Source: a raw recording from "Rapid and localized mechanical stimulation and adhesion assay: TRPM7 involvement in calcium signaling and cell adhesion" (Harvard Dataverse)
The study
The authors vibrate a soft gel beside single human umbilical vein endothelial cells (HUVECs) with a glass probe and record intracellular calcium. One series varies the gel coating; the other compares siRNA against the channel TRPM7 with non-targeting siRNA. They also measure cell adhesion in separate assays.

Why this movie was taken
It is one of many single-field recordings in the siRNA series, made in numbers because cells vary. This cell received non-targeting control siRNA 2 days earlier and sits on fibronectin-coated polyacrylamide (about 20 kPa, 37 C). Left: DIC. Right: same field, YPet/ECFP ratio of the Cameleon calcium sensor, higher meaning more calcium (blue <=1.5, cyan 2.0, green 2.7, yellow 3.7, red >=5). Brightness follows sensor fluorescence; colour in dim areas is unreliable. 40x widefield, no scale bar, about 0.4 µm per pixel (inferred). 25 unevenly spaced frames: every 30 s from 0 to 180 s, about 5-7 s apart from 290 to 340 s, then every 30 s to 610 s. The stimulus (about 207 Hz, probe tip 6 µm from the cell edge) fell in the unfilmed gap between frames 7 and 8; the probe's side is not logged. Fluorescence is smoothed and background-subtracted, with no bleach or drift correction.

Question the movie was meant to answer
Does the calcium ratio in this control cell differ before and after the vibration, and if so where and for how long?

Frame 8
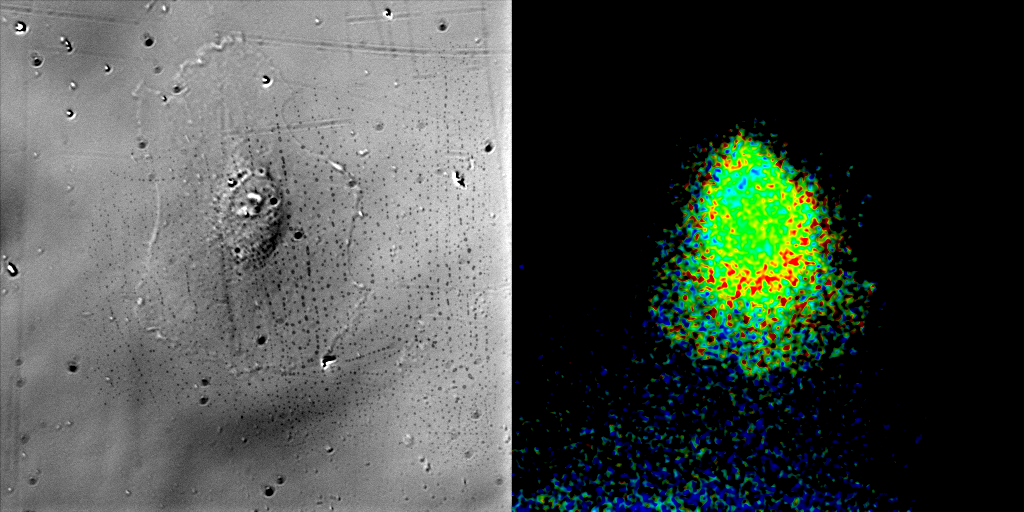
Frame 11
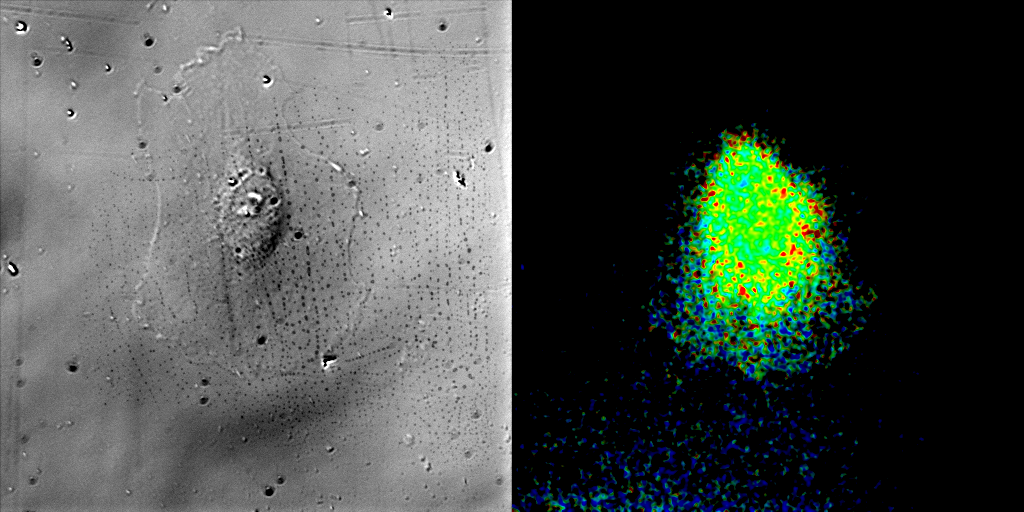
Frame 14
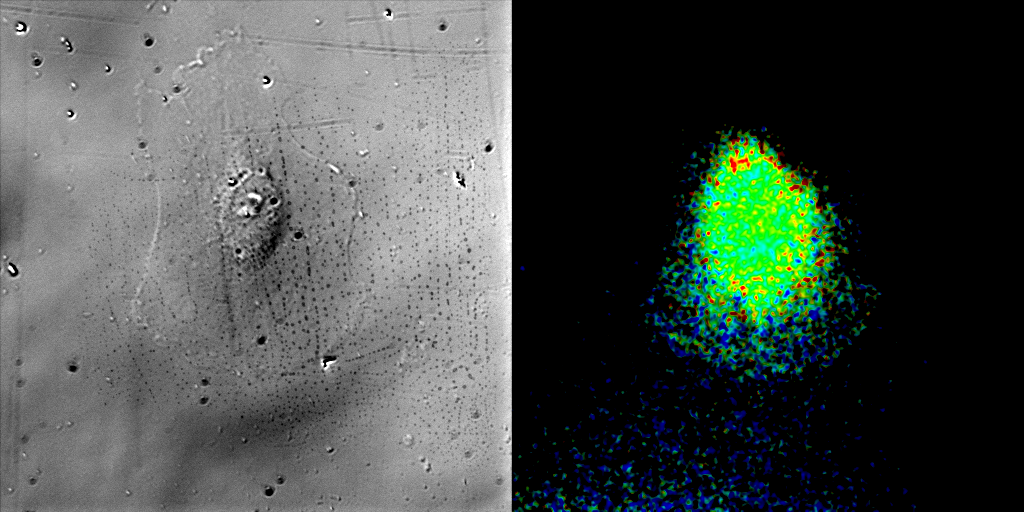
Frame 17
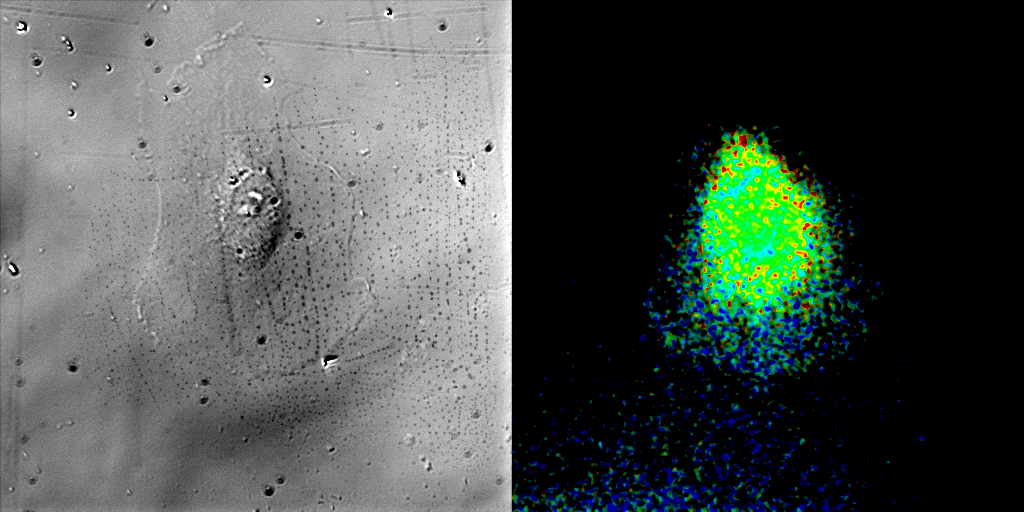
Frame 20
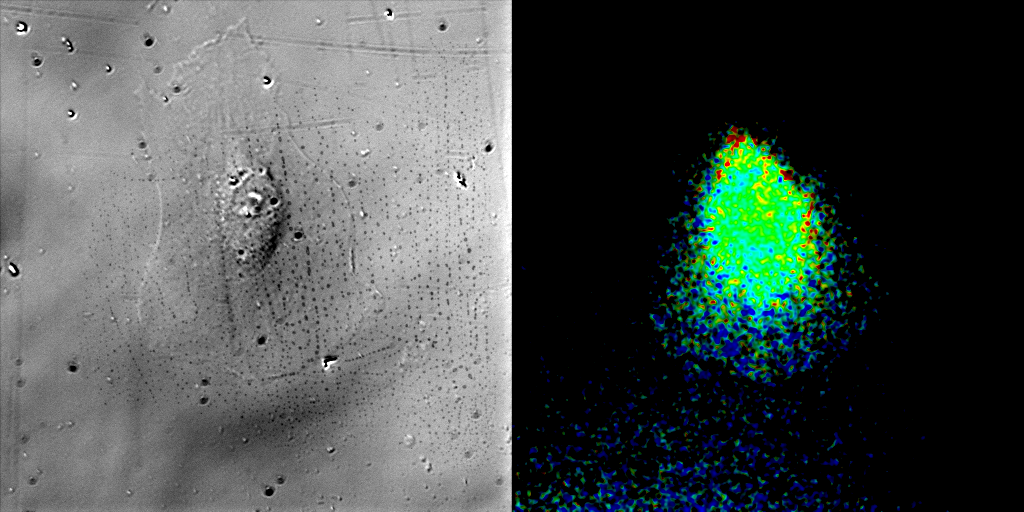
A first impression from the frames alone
The front-rear calcium gradient reverses after vibration. Seen: in frame 8 the band behind the body is hottest and the front of the body still has patches near resting ratio. Within a few frames the front catches up and the rear falls, and from about frame 18 the front is highest until the end. A fixed optical difference or uniform bleaching cannot reverse a gradient. Inference: calcium entered or was released first at the rear and reached the front late, or a second, longer-lasting source sits at the front or around the nucleus. The stimulus gap hides the origin, and fast clearance from the thin rear explains only half of the pattern.

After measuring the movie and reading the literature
Vibration flips a resting calcium slope only briefly
After the gel was shaken, calcium in this one blood-vessel cell was highest at one end for about 20 to 30 seconds, then evened out and fell back towards the slight slope the cell already had before the shaking.

Two limits come first. The probe side is not logged and the stimulus is unfilmed, so the cause cannot be tested here. Only a colour-coded ratio is available, already smoothed and background-subtracted. That processing could bias the resting slope, thin edges and the small late difference; it is unlikely to make the large, brief change in the bright core.

The first reader saw calcium rear-high and then front-high. In this one cell the early part is real. At rest the front was already higher, about 2.08 against 1.92. In the first frame after vibration the rear reached 3.44 and the front 2.71, ten resting standard deviations from rest and twelve in the brightest pixels. The front was not near rest, however: it had risen by 30% and gained only about 5% more. The rear then fell from 1.79 to 1.43 times its baseline within 23 s. The imbalance faded with a time constant of 22-28 s, and the rise was nearly uniform by frames 14-17.

The late front-high state is mostly the resting slope returning: -0.121 against -0.080, or -0.085 against -0.060 in bright pixels. A small excess remains in every mask. It is borderline (p 0.02-0.08) and could mean slower recovery at the front. Dim edge pixels show an early shift without a sign flip and a larger late excess, but their colour is unreliable.

Other movies support only part of this. Of four responding recordings, three show the early one-ended excess, also along an axis fixed in advance; the fourth, C7, is saturated. Two of four return to within one standard deviation of rest. TRPM7 0110 C1 overshoots, with about half of its near-end resting pixels clipped, and C7 does not fully return. The decay is much slower in 0106 C1, so 20-30 s applies to this cell alone. That cell also lit up at its opposite end, so a second focus is possible in this dataset.

My explanation, about 80% likely for most of the pattern here, is a local rise that evens out and leaves a slowly decaying whole-cell elevation on a resting slope. That the hot end faced the probe is inferred: the 2011 paper places the probe below the cell, and four of four judgeable responses, this one included, are hottest towards the bottom. Diffusion, clearance, entry and store release are untested.

The source paper reports rises that are stronger near the probe. The nearest paper, PMC3203865, separates near, middle and far thirds. What is left is a small correction: divide each region by its own baseline before calling a gradient reversed.

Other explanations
1. A second, longer-lasting front or nuclear source, or slower recovery there (about 10%). For: consistent late excess of 0.025-0.05; foremost band 1.30 fold in frames 18-25 against 1.17-1.24 elsewhere; 0110 C1 overshoots the same way. Against: about 1-1.7 SD here, absent in the two bright unclipped recordings C14 and 0106 C1, and the foremost band is thin edge.
2. A wave from the rear reaching the front late. For: about 5% front gain after frame 8. Against: most of the front rise was already present. A wave within the gap cannot be excluded.
3. Faster clearance from the thin rear (about 25% as a contributor, overlapping the main account). For: rear 1.11-1.13 against front 1.15-1.24 fold in frames 23-25. Not separable from spreading.
4. Noise or display artefact for the early flip (under 3%). Against: 10-12 SD in well-lit regions, little drift.
5. Background error or sensor thickness. Could shape the resting slope, edge values and small late excess. To mimic the frame-8 rear in a simple fixed-YPet calculation, the ECFP signal would have to be wrong by 45% there and 23% in front; unlikely in the bright core, not tested on raw channels.

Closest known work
Nearest: PMC3203865 (opened by passages). Same group, cell type, sensor and a similar vibrating probe; cells split into closer, middle and farther thirds, with time courses in Fig 2 (caption only); 80% global, 20% local responses. Same: a near-high or whole-cell rise. Left as new: only the check that the late slope in this cell is mostly its resting slope; I found no mention of that in the passages read.
PMC4422584 (opened by passages): same dataset; near exceeds far. No slope over time.
PMC3531288 (opened by passages): poked HUVEC chains; intercellular waves, per-cell signals.
PMC8158756 (opened by passages): review; resting calcium higher at the rear of migrating cells. Opposite to the slope here, but this cell's front is only the first reader's label and migration is not established.

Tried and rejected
A late front source: largely removed by dividing each region by its baseline, but a small excess remains. Noise for the early flip: rejected with bright pixels. Circular choice of regions in the other movies: repeated with a fixed vertical axis, same result in the 3 judgeable responders. C7 as a replicate: dropped for saturation. DIC change as probe locator: inconsistent. Brightness-matched edge pixels: reported, but unreliable colour. The neighbour at the bottom edge changed little, 1.56 to 1.64 at frame 8. Side note: in TRPM7 0106 C1 the opposite end lit up 12-19 s after the first post-stimulus frame, before the middle did; one cell, not pursued, and it shows that a second focus can occur in this dataset.

